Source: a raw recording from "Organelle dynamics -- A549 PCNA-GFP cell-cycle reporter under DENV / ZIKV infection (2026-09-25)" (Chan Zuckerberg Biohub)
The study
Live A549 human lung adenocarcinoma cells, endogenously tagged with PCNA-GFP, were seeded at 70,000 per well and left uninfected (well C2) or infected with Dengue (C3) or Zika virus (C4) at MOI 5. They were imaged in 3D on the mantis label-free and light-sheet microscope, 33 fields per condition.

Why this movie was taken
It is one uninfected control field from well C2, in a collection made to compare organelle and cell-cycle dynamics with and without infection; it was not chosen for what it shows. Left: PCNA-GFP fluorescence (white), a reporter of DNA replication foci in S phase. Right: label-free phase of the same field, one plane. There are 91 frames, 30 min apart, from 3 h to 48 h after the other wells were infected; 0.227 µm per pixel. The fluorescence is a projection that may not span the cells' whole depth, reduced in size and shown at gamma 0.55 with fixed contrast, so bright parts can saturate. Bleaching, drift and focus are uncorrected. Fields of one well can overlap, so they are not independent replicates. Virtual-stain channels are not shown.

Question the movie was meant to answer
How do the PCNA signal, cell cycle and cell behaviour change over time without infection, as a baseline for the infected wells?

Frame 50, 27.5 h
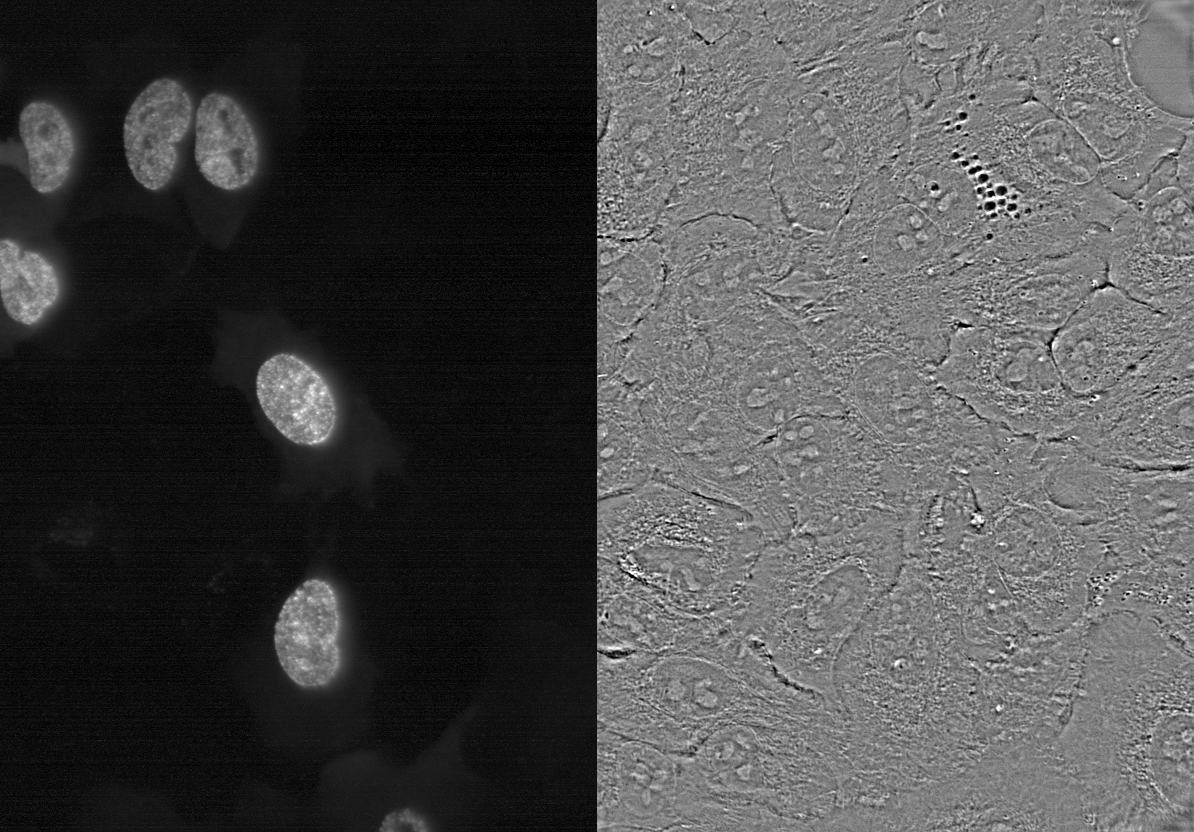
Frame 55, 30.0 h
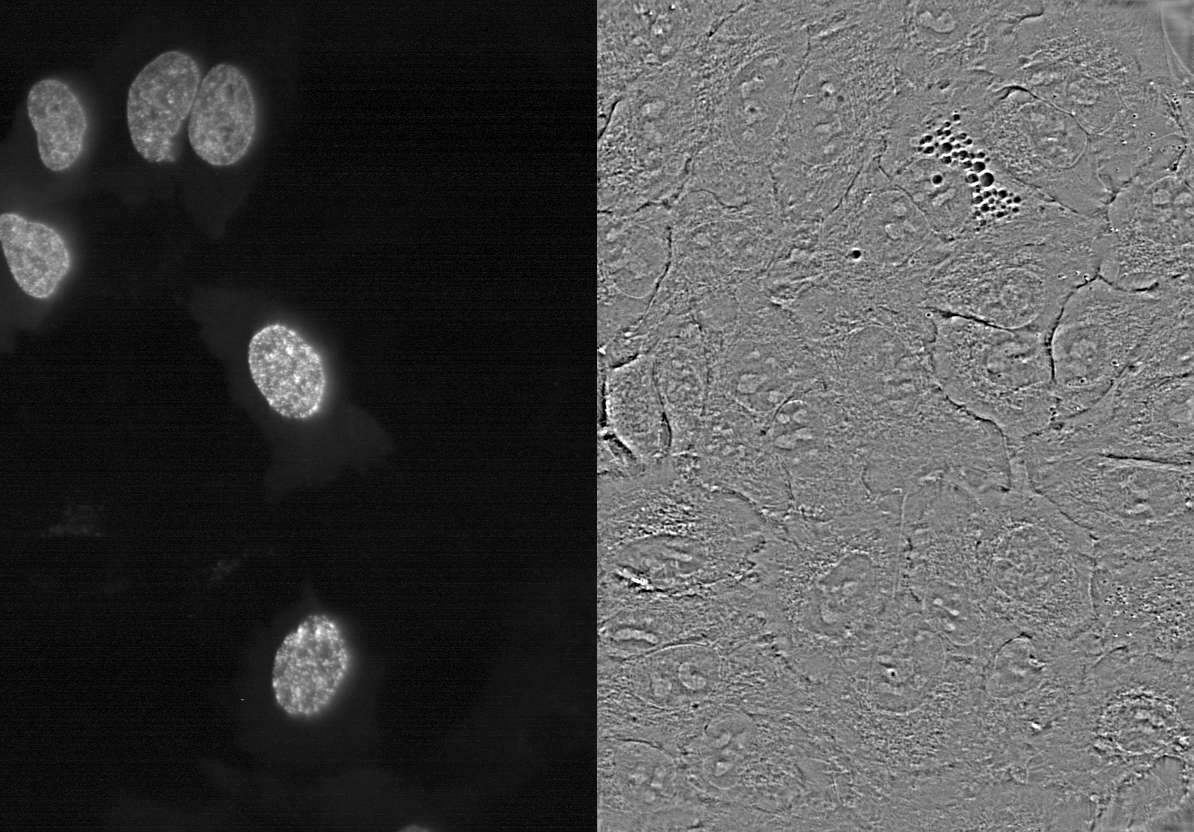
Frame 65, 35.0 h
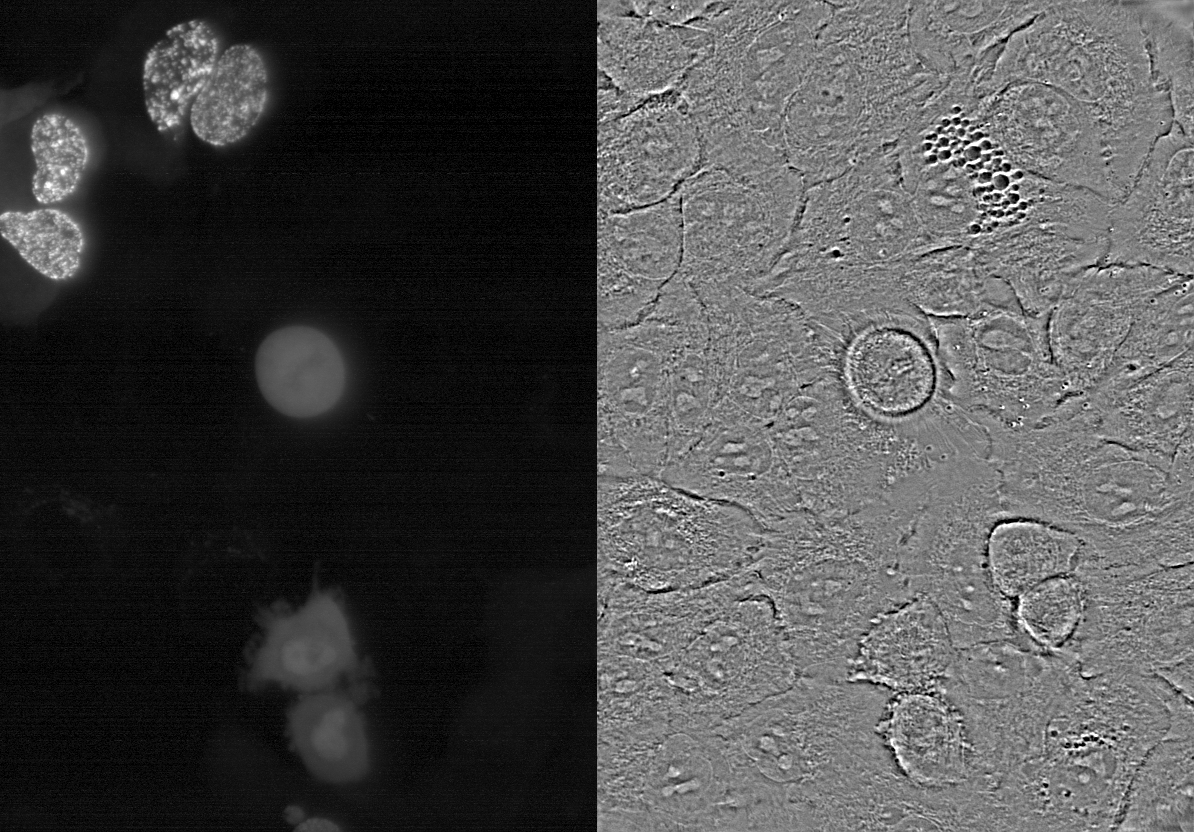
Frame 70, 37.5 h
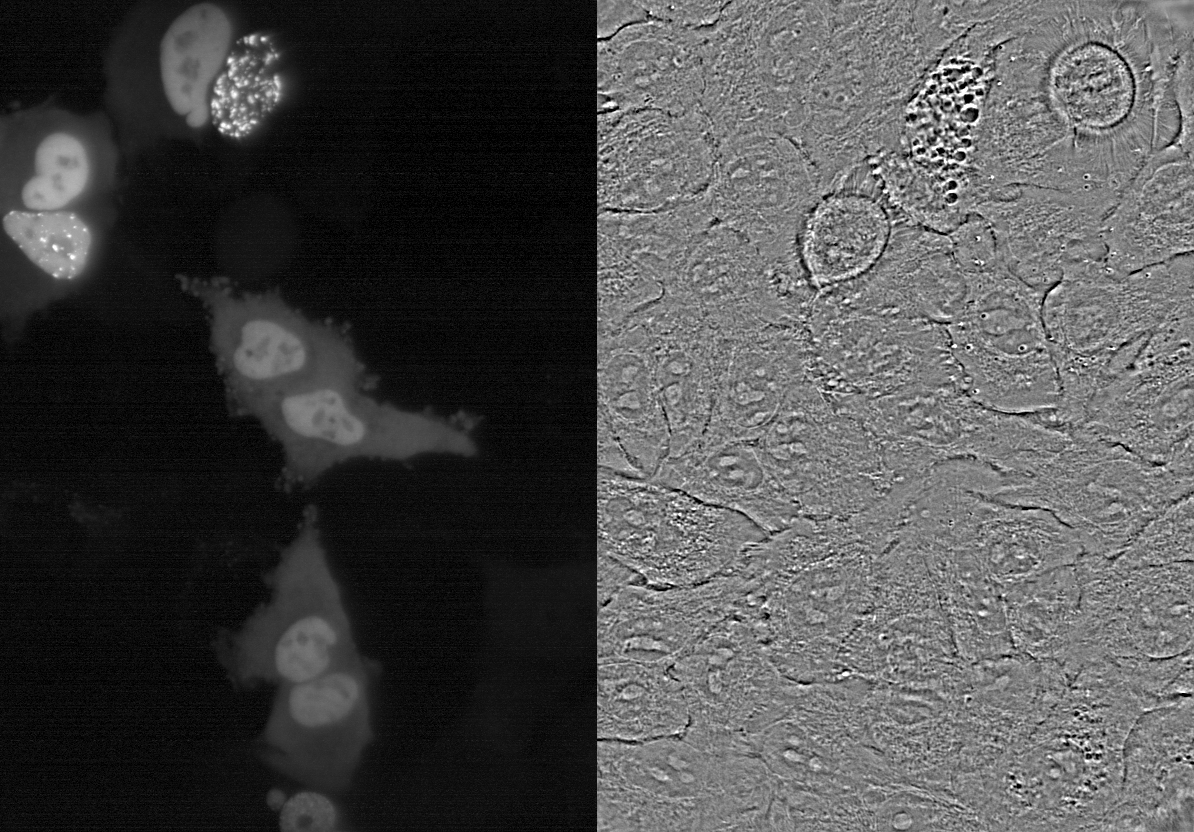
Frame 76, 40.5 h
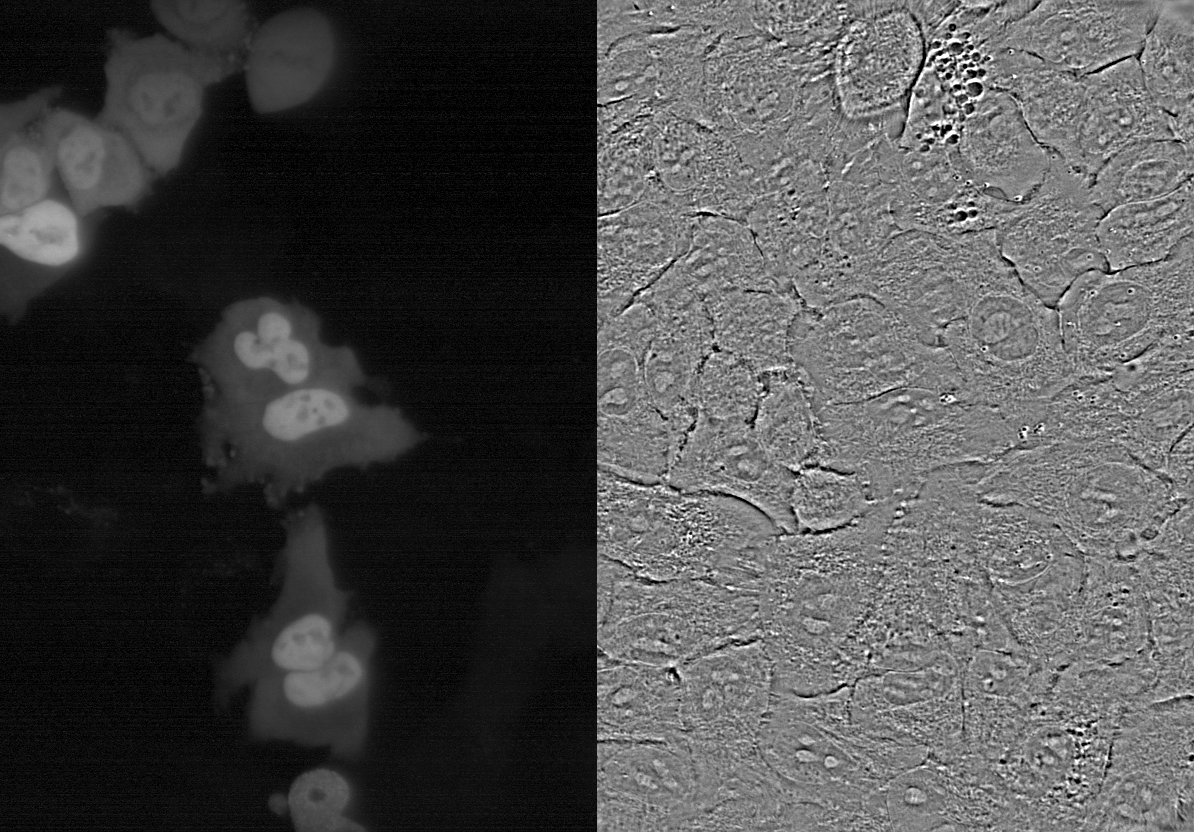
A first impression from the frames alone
Micronucleated progeny of the giant cell starts S phase early but later sits with smooth PCNA and does not divide in view. Seen: a nucleus with a small PCNA-filled body beside it gains foci at 26.5 h; from 37.5 to 45 h a nucleus with such a body is smooth and does not divide, remaining at the edge until 48 h. Other labelled cells spend about 1.5-4 h in smooth G2. Known: multipolar division of polyploid cells missegregates chromosomes, and micronuclei can replicate poorly. Inference: it may be held in a G2-like or arrested state after aberrant replication. The nucleus leaves view in part between about 28.5 and 34.5 h, so it could instead be a sibling or a daughter in G1.

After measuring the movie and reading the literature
One micronucleated daughter's replication spots fade mid-replication
A giant uninfected cell split into three; one daughter, with a small extra nucleus, began DNA replication together with its sisters, but its replication spots faded over about 10 hours without the usual late-replication pattern and it did not divide by the end, while the one sister that could be followed kept replicating.

What cannot be tested comes first: the movie has no DNA, EdU, p21 or damage signal, so whether replication stalled is inferred from PCNA alone, in one cell.

The first reader worried that the early micronucleated nucleus and the late smooth one might be different cells. They are the same. The overlapping field C_2_0355 lets the cell be followed in every frame from f40 to f91, with no division.

A giant nucleus of about 690 um2, roughly twice an ordinary smooth G2 nucleus, finishes S, rounds at f33-35 and divides three ways. One product has a kidney-shaped nucleus, one has more than one nucleus, and one has a bilobed nucleus with a micronucleus.

Foci appear at f48 in the micronucleated cell, f48-49 in the sister and f49 in the third: synchronous, not early. By eye the micronucleus forms foci in step.

The two siblings that can be followed then part. Their textures coincide for about 5 h. The sister's foci strengthen again and its PCNA rises about ninefold by 48 h, still in S. In the micronucleated nucleus texture falls from 0.23 to about 0.11 and finally 0.095, and PCNA plateaus at 2.3 times its pre-S value, then falls 23%. All three ordinary nuclei measured end S differently: texture peaks at 0.28-0.39 and collapses to 0.07 within one or two frames. So the fade is seen in 1 of 2 siblings and 0 of 3 ordinary nuclei.

Could the processing make this? General bleaching is ruled out by the sister. Texture shared by two acquisitions argues against focus loss. The projection may not span the full depth, and flattening could enlarge area and dilute signal, but integrated PCNA falls too. Gamma was inverted with an estimated black point, so amounts are relative, and the sister saturates in part.

Against my reading: area doubled; texture stayed slightly above G1 and G2 until f90, although the stitch seam may inflate it; the sister had not finished S after 21 h, so failure to divide is weak evidence. A slow dim S, or an atypical S followed by G2 arrest, remains possible. Loss of tagged PCNA alleles should dim foci without flattening their contrast.

Best explanation, inferred: stall in or withdrawal from S after missegregation. The nearest opened paper reports longer, stressed first S phases and some arrest after induced missegregation; tetraploid S is abnormal too, and PCNA granularity normally peaks at the end of S. What is left as new is one lineage in which siblings enter S together and then differ. A coarse view of four other movies showed no second case. DNA content, EdU and p21 would decide.

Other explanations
(1) Very slow, dim S still under way (about 18%). For: area doubling; sister S over 21 h; texture plateau 0.10-0.12; speckle shared by two acquisitions. Against: overlap-only texture reaches the G1 range by the end; PCNA falls.
(2) Replication completed by an atypical route, then prolonged G2 or G2 exit (about 13%). For: area doubling, smooth state. Against: no late foci and no abrupt transition with the cell in view every 30 min; in the two ordinary nuclei followed, texture above 0.25 lasts about 2-4 h, so several frames would catch it.
(3) Loss of tagged PCNA alleles by missegregation (about 6%). For: only some cells are labelled; segregation may be unequal. Against: should dim foci but keep relative contrast; signal rose 2.3-fold after entry. Not testable here.
(4) Bleaching, focus, projection or gamma artefact (about 3%). Against: sister gains about ninefold in the same field; two acquisitions share the texture (r 0.61-0.83 versus 0.11-0.40 shifted, f66-91).
(5) Different cell or unseen division: excluded by the overlapping field.

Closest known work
Nearest, PMC10008630 (opened, passages): RPE-1 PCNA-GFP cells after induced missegregation show replication stress and a longer first S (540 versus 662 min), and some aneuploid cells arrest. Same: impaired first S after missegregation, read from PCNA foci. Differs: induced, near-diploid RPE-1; S timed from appearance to disappearance of foci. Left as new, within the passages read: one spontaneous three-way division in A549 whose siblings enter S together and then differ, one fading without late foci.
PMC5464964 (opened, passages): endogenous PCNA granularity peaks at the end of S, and PCNA loss marks cell-cycle exit (not in HeLa). It gives the benchmark; not a missegregation study.
PMC8986533 (opened, passages): tetraploid cells enter S with too few replication factors and fewer PCNA foci; not daughters of a three-way division.
PMC2289843 (not opened, abstract): near-random segregation in multipolar mitoses.
PMC6092349 (not opened, abstract): high aneuploidy leads to senescence.
PMC11876327 (not opened, abstract): p21-dependent quiescence in lung cancer lines; a lead.

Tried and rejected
Segmentation of the micronucleus gave unstable areas, so its foci are reported by eye. The lower sibling leaves the left edge of 0355, so its fate is unused. Sister area and PCNA at about f78-80 are inflated by merging with a neighbour; f87 of the micronucleated track is a similar glitch. Shared speckle is not proof of replication: G1 frames also correlate (f45 r 0.78, f47 r 0.70; shifted 0.53-0.54), while f43 fails the control (0.20 versus shifted 0.37), and for f41 and f48-50 the shifted control could not be computed. Searches in checks returned no closer match. Not run: frame-by-frame tracking of the four other movies, or a search for other three-way divisions.

